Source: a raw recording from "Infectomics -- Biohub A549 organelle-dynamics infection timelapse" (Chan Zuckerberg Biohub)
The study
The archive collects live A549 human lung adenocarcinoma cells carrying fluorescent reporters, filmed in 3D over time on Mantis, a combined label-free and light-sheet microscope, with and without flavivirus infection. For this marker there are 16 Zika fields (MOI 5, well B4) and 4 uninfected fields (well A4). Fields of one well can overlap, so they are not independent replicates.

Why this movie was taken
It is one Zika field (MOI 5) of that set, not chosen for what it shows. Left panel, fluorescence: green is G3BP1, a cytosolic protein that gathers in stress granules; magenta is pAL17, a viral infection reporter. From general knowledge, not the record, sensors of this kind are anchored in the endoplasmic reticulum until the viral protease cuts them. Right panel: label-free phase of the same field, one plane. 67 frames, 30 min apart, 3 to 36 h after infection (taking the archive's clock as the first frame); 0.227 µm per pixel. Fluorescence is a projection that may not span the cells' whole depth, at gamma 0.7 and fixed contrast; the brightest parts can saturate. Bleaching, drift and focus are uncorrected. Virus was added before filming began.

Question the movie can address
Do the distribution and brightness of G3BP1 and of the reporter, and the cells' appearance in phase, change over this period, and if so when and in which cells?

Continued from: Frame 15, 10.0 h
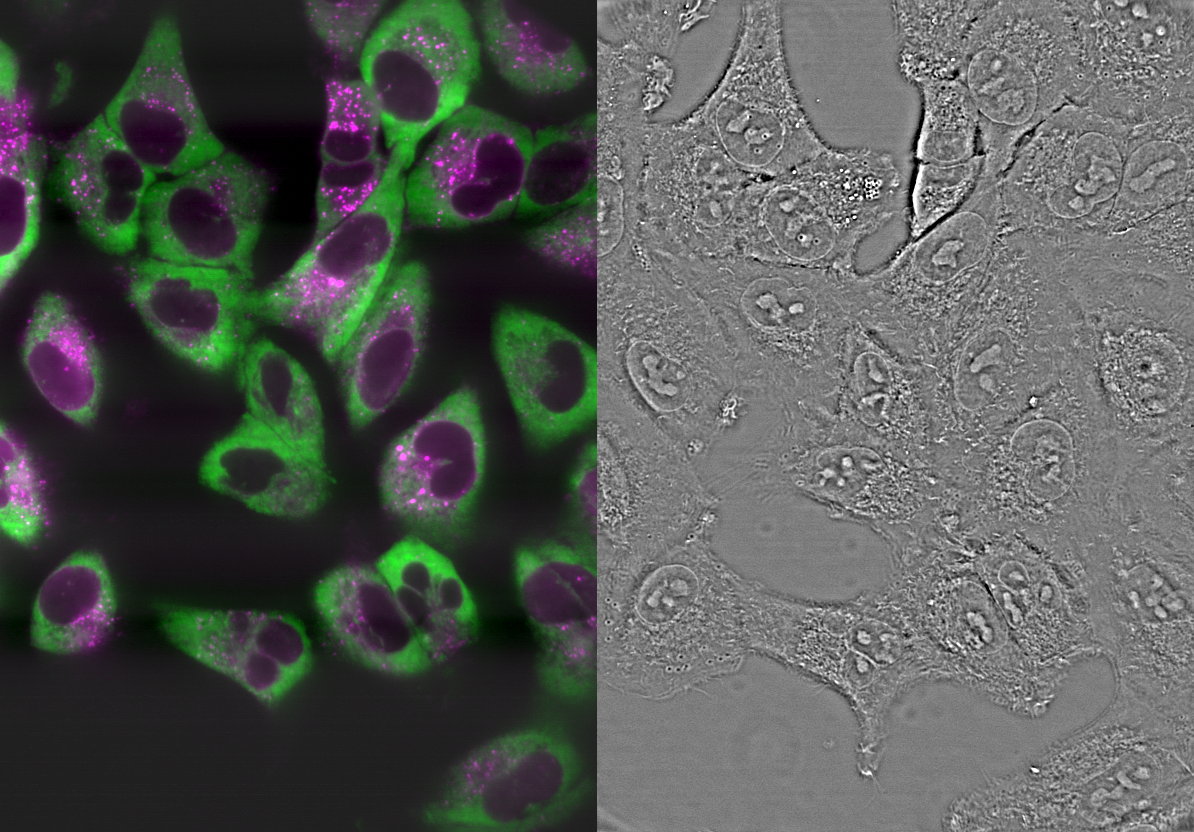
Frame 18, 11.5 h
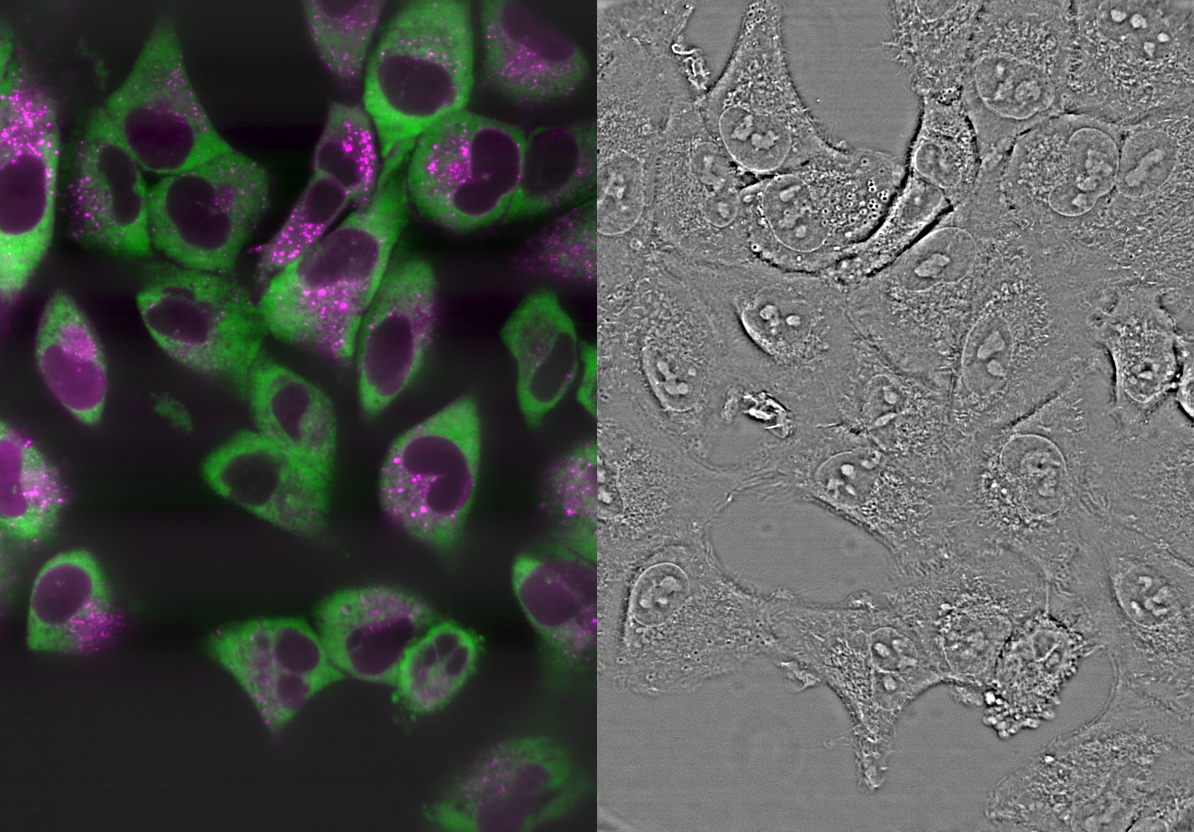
A third cell divides over this interval. The polygonal cell near the right edge of the field, with low pAL17, still excludes G3BP1 from its nucleus at 10 h. By 10.5 h it has rounded and G3BP1 spreads through the former nuclear space, as expected once the nuclear envelope opens. At 11 h a smaller, blebbing body lies beside a second one cut off by the field edge. At 11.5 h both are spreading, and the visible daughter has a nucleus that again excludes G3BP1. Division therefore continues more than 11 h after virus exposure.

In the lower group, the G3BP1-rich cell with several nuclear lobes abruptly contracts between 11 and 11.5 h. Its surface blebs, phase turns coarse, and the lobes blur yet still exclude G3BP1. This could be transient retraction, mitotic entry or early death.

The first daughter pair elongates into the gap beside it. G3BP1 elsewhere remains diffuse. Most nuclei still hold less pAL17 than their cytoplasm, but two cells toward the left edge stand apart: a spindle-shaped cell keeps its nuclear signal while a neighbour's fades, and a cell just entering at the edge brings in a brighter nucleus still. Protease release is possible, though expression level could also differ.

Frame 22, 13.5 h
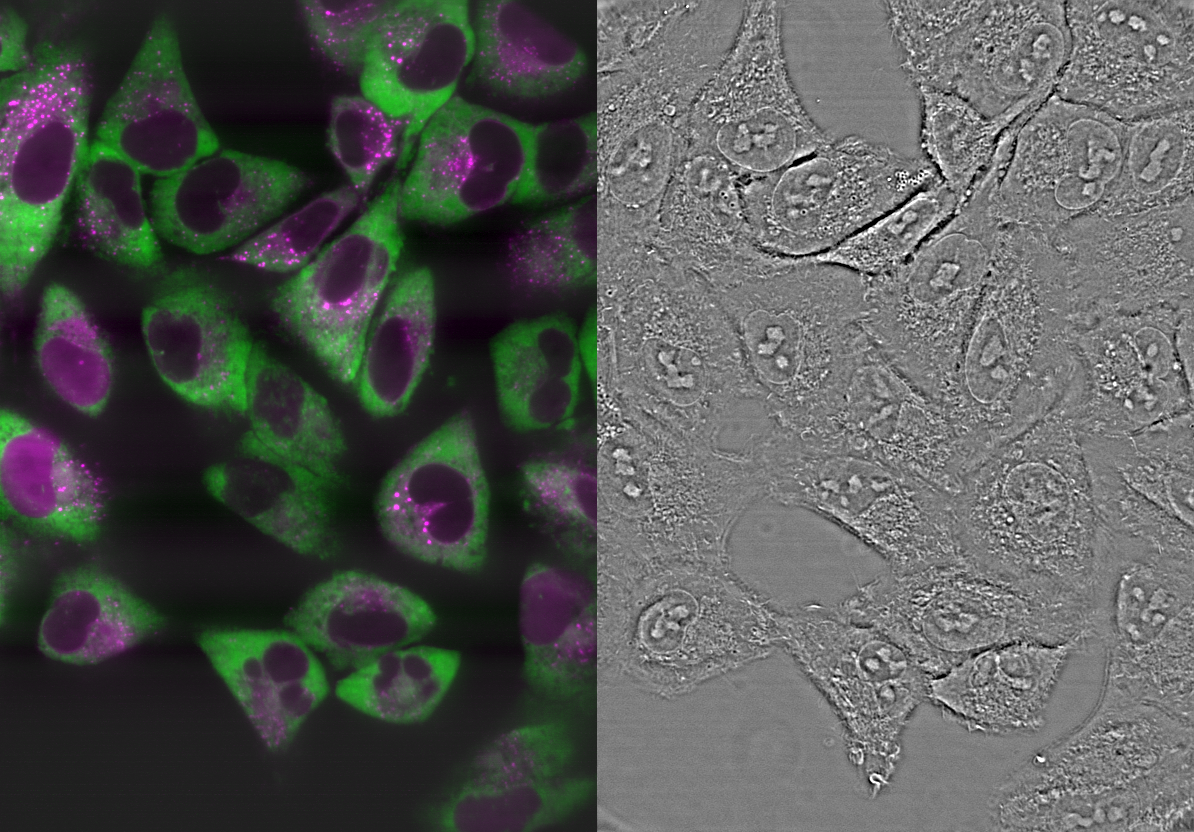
The contracting G3BP1-rich, multilobed cell is neither dividing nor dying: it respreads by 12 to 12.5 h, draws in and blebs again at 13 h, then is flat by 13.5 h. Its nuclear lobes exclude G3BP1 throughout, so this is probably bursts of cortical actomyosin contractility with reversible loss of adhesion.

Three cells now carry distinctly more nuclear pAL17 than their neighbours. In the left-edge cell it strengthens by about a fifth between 12 and 13.5 h; the nearby spindle-shaped one edges up, and a cell at the lower right edge also shows a bright nucleus. Because signal elsewhere is fading, as bleaching would cause, a rise is more telling than its size suggests. Reporter freed by viral protease is plausible, but high expression or a change in focus could contribute, and most nuclei remain darker than their cytoplasm.

The first daughter pair separates, keeping a thin link, and the lower cell stretches into a spindle. G3BP1-containing beads beside the pAL17-rich neighbour lie along its margin, suggesting blebs or retraction remnants rather than stress granules. Cytoplasmic G3BP1 stays diffuse.

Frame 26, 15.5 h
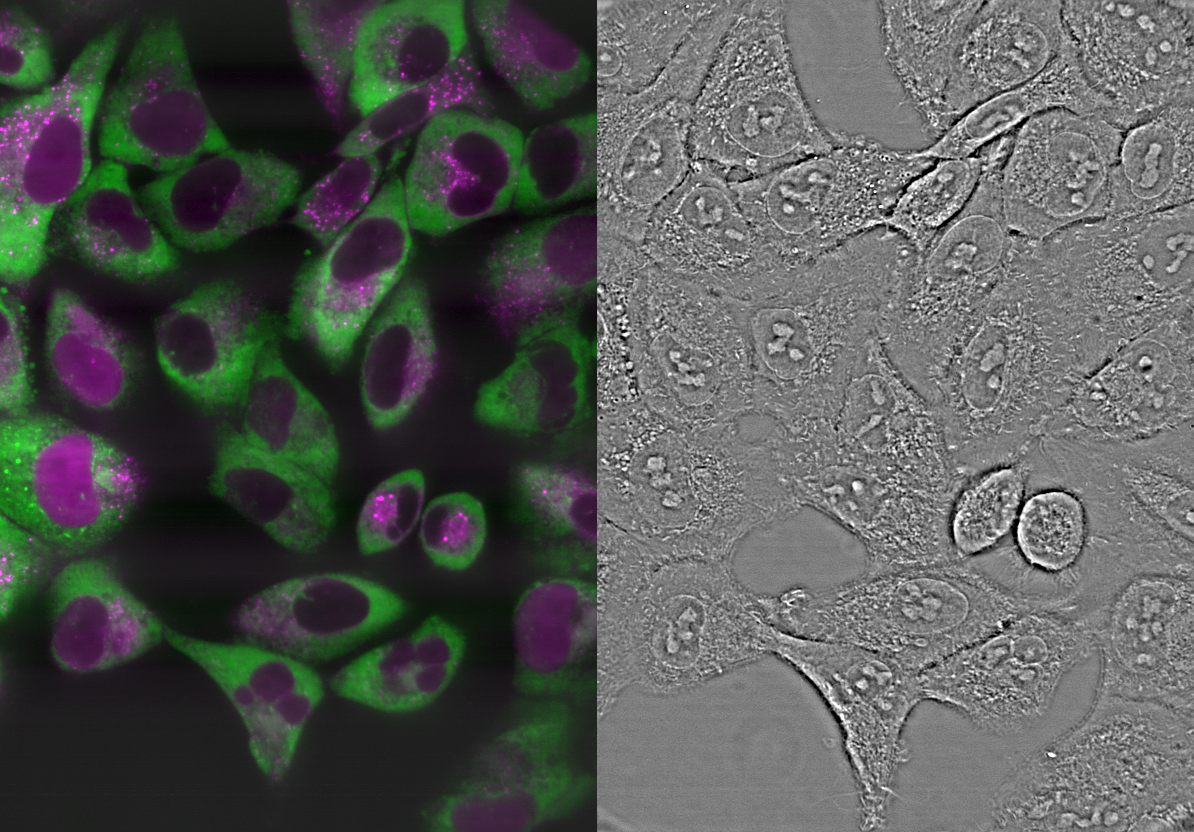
One cell now makes what look like stress granules, the first in this movie. The left-edge cell with the strongest nuclear pAL17 keeps diffuse G3BP1 through 15 h; by 15.5 h many bright G3BP1 foci lie within its cytoplasm, and a patch of G3BP1 sits in the notch of its nucleus. Its nuclear pAL17 had climbed to a plateau by about 14.5 h, which makes infection with protease cleavage more likely. In other work, viral double-stranded RNA activates PKR, which phosphorylates eIF2α, stalls initiation and drives G3BP1 condensation; that may be happening here. The notched nucleus would fit a perinuclear viral replication compartment, but this is a guess. Elevated pAL17 alone is not sufficient: the spindle-shaped cell with high nuclear pAL17 stays granule-free. The reporter is meanwhile shifting more widely: by 15 h about a third of the measurable nuclei outshine their cytoplasm, many of them dim cells that are easy to overlook.

A cell with a nucleus still darker than its cytoplasm divides. It rounds at 14 h, G3BP1 enters its former nuclear space, two daughters appear by 15 h, and their nuclei exclude G3BP1 again at 15.5 h.

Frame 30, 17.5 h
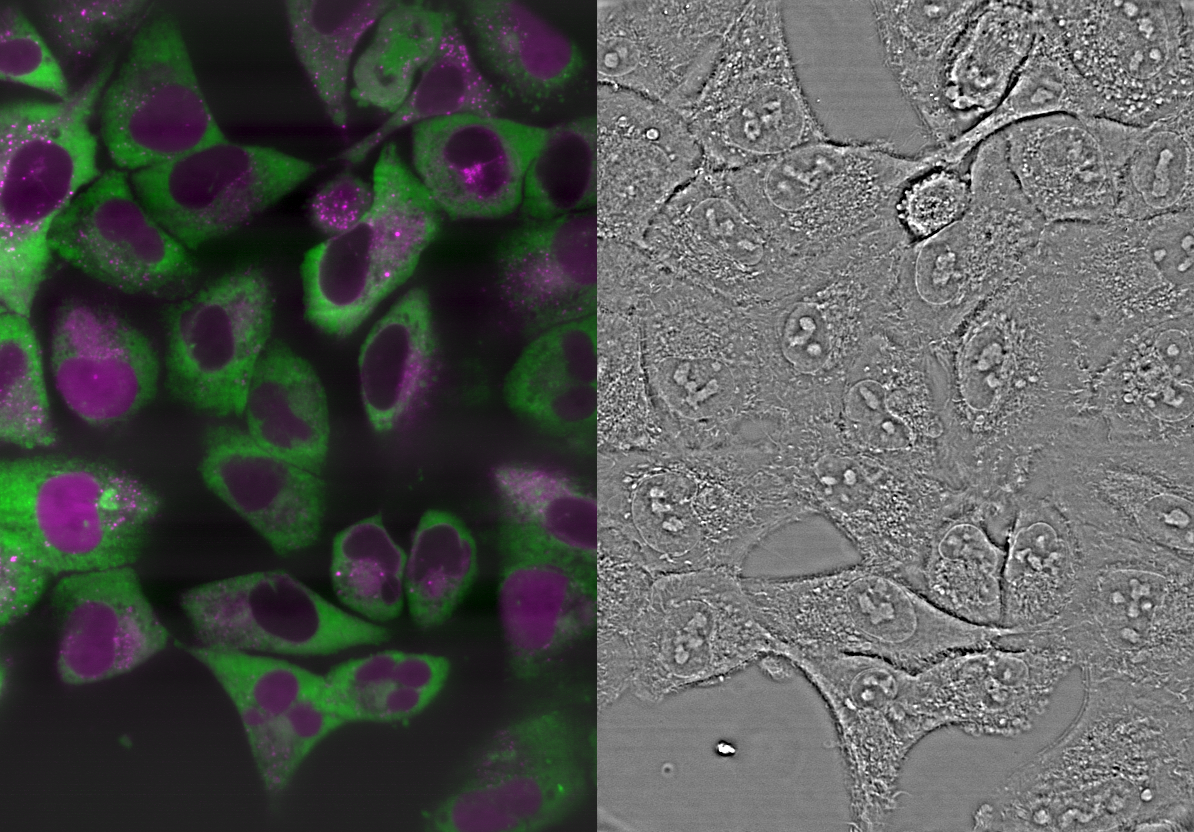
The stress granules at the left edge are transient, and G3BP1 is left concentrated beside the nucleus. In the cell with strong nuclear pAL17, the scattered foci thin out by 16 h, only a few remain at 16.5 h, and almost none are visible by 17.5 h, while the patch in the nuclear notch becomes brighter and more compact. Translation may have partly resumed, or the virus may have suppressed granules; in other work, Zika changes where stress-granule proteins sit and blocks arsenite-induced granules (PMC6613768). Whether this patch is a replication site cannot be told without a viral marker. The spindle-shaped cell, its nuclear pAL17 still rising, remains granule-free.

The reporter has now shifted across the culture: by 16.5 h most measurable nuclei carry more pAL17 than their cytoplasm. One of them, a dim lower-right cell, shows several G3BP1 foci at 17 h and one obvious focus at 17.5 h, perhaps another brief response.

At the top, a cell rounds by 16.5 h and G3BP1 surrounds a dark chromosome-like patch; its elongation at 17.5 h suggests late mitosis. The small pAL17-rich cell contracts into a sphere, with mitosis, retraction or death still possible.

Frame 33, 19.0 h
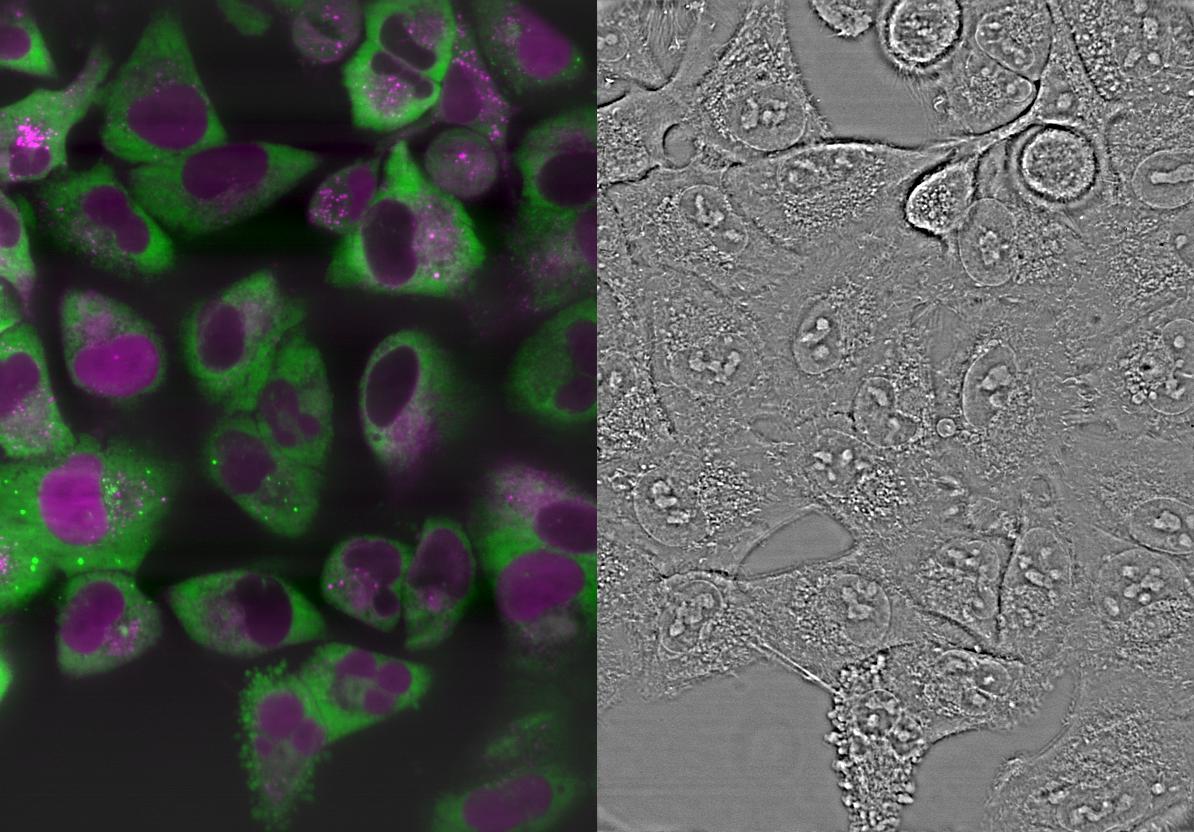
Stress granules now return in the left-edge cell with strong nuclear pAL17: by 18 h new G3BP1 foci dot its cytoplasm away from the nucleus and persist to 19 h, while the juxtanuclear patch breaks into small spots. The patch was therefore not a stable endpoint. In other work, infected cells cycle through stress granules as PKR-driven eIF2α phosphorylation is countered by GADD34; that could explain this second wave.

The cell just below it forms foci too by 18 h, and a small juxtanuclear G3BP1 body by 19 h. So does the lowest of the three central cells by 18 h. That cell expresses little reporter, but its nuclear pAL17 drew level with its cytoplasm at 17.5 h and passed it by 18 h, so foci and probable cleavage arrive together. Release is still not sufficient, because the spindle-shaped cell has no foci.

The top cell has divided, and its daughters' nuclei exclude G3BP1 by 19 h. The nearby cell with the perinuclear pAL17 cluster rounds into a sphere, as does another at the top edge; both probably are entering mitosis. The small pAL17-rich cell relaxes with an intact nucleus, so it had retracted. The multilobed cell blebs vigorously again at 19 h.

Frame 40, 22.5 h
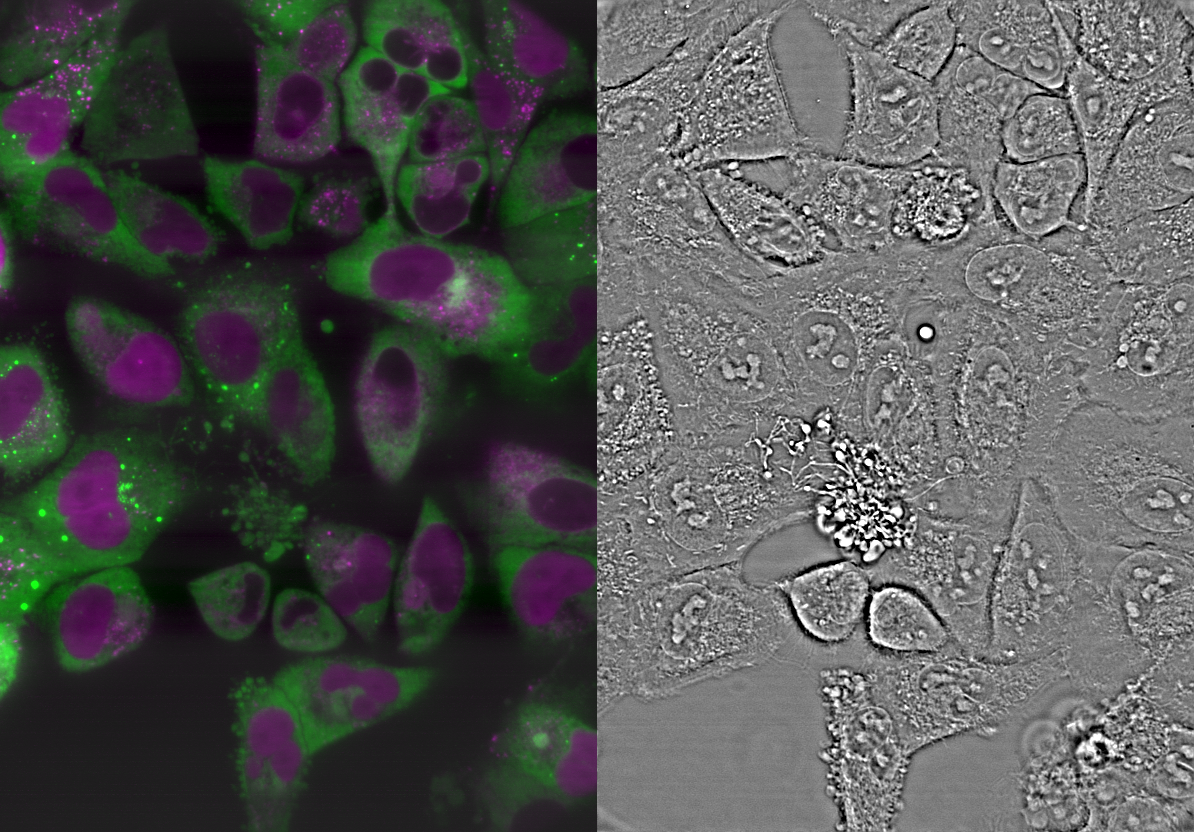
The infection response is spreading, and cells are now dying. The lowest central cell, which had foci at 18 to 19 h, largely loses them by 20 h and by 21 h has collapsed into G3BP1-containing blebs, probably apoptotic bodies. A cell in the lower-right corner, which had shown brief foci earlier, fragments by 20 h. Both had dim reporter, but more in the nucleus than in the cytoplasm, so probable cleavage and a granule response preceded both deaths.

The left-edge cell keeps its granules through 22.5 h, so this second wave is sustained. A right-edge cell gains foci by 19.5 h, the left-edge cell's upper neighbour by 21.5 h, and the upper central cell by 22.5 h, after its nuclear pAL17 rose. In the upper-left cell, nuclear pAL17 rises as its bright cluster disperses, consistent with cleavage and release. The large G3BP1-rich cell gains nuclear pAL17 and, by 21 h, a juxtanuclear G3BP1 patch, possibly a replication-associated compartment.

Several cells still divide, including one below the dead cell. The cell with the perinuclear pAL17 cluster stays round for about three hours before two daughters show at 21.5 h, a slow mitosis. The top triangular cell abruptly loses nuclear exclusion and dims at 22.5 h; mitotic entry or membrane rupture could explain this.

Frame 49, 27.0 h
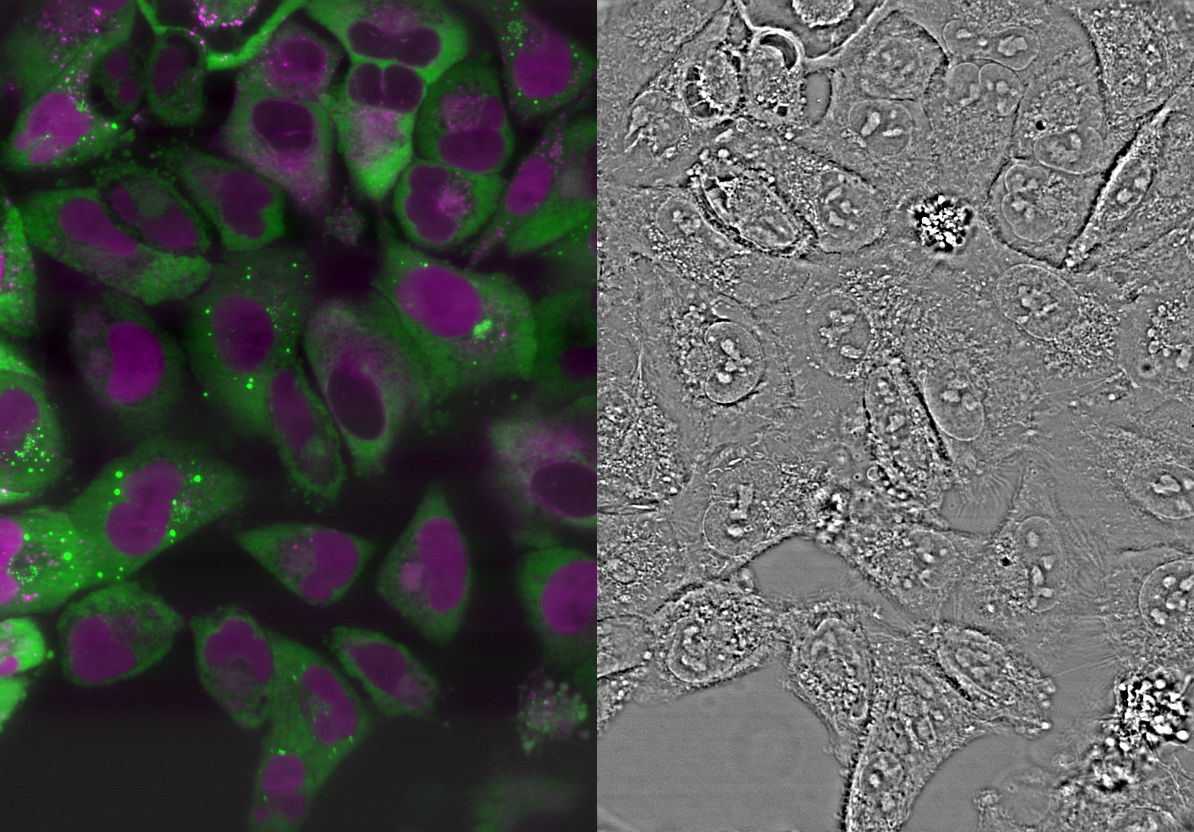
The infected culture now holds persistent stress granules, while cells around them both divide and die. In the left-edge cell with the notched nucleus, the crowded juxtanuclear G3BP1 foci resolve by 25 h into separate round bodies, still present at 27 h. Such rounding fits liquid-like granules while translation stays repressed. In the large G3BP1-rich cell, scattered foci appear by 24 h and the diffuse patch condenses by 25 h into a compact body beside the nucleus, its nature still unknown. The lower group shows foci by 25 h that largely fade by 27 h.

A lower-right cell with nuclear pAL17 carries one compact juxtanuclear G3BP1 body at 23 to 24 h. The body dims as scattered foci appear at 25 h, so G3BP1 may be redistributed between them, and the cell collapses into fragments between 26 and 26.5 h; neither form prevented its death. The small rounded cell with pAL17 puncta fragments by 24.5 h, probably apoptosis. The strongly pAL17-positive spindle-shaped cell remains granule-free.

The top triangular cell was entering mitosis, not rupturing: it rounds by 23 h and divides by 25.5 h. That is some three hours, like the cell with the pAL17 cluster but longer than the hour or so of most earlier divisions, perhaps a mitotic delay. Its daughters rebuild nuclei, yet dark vacuoles surround them by 27 h.

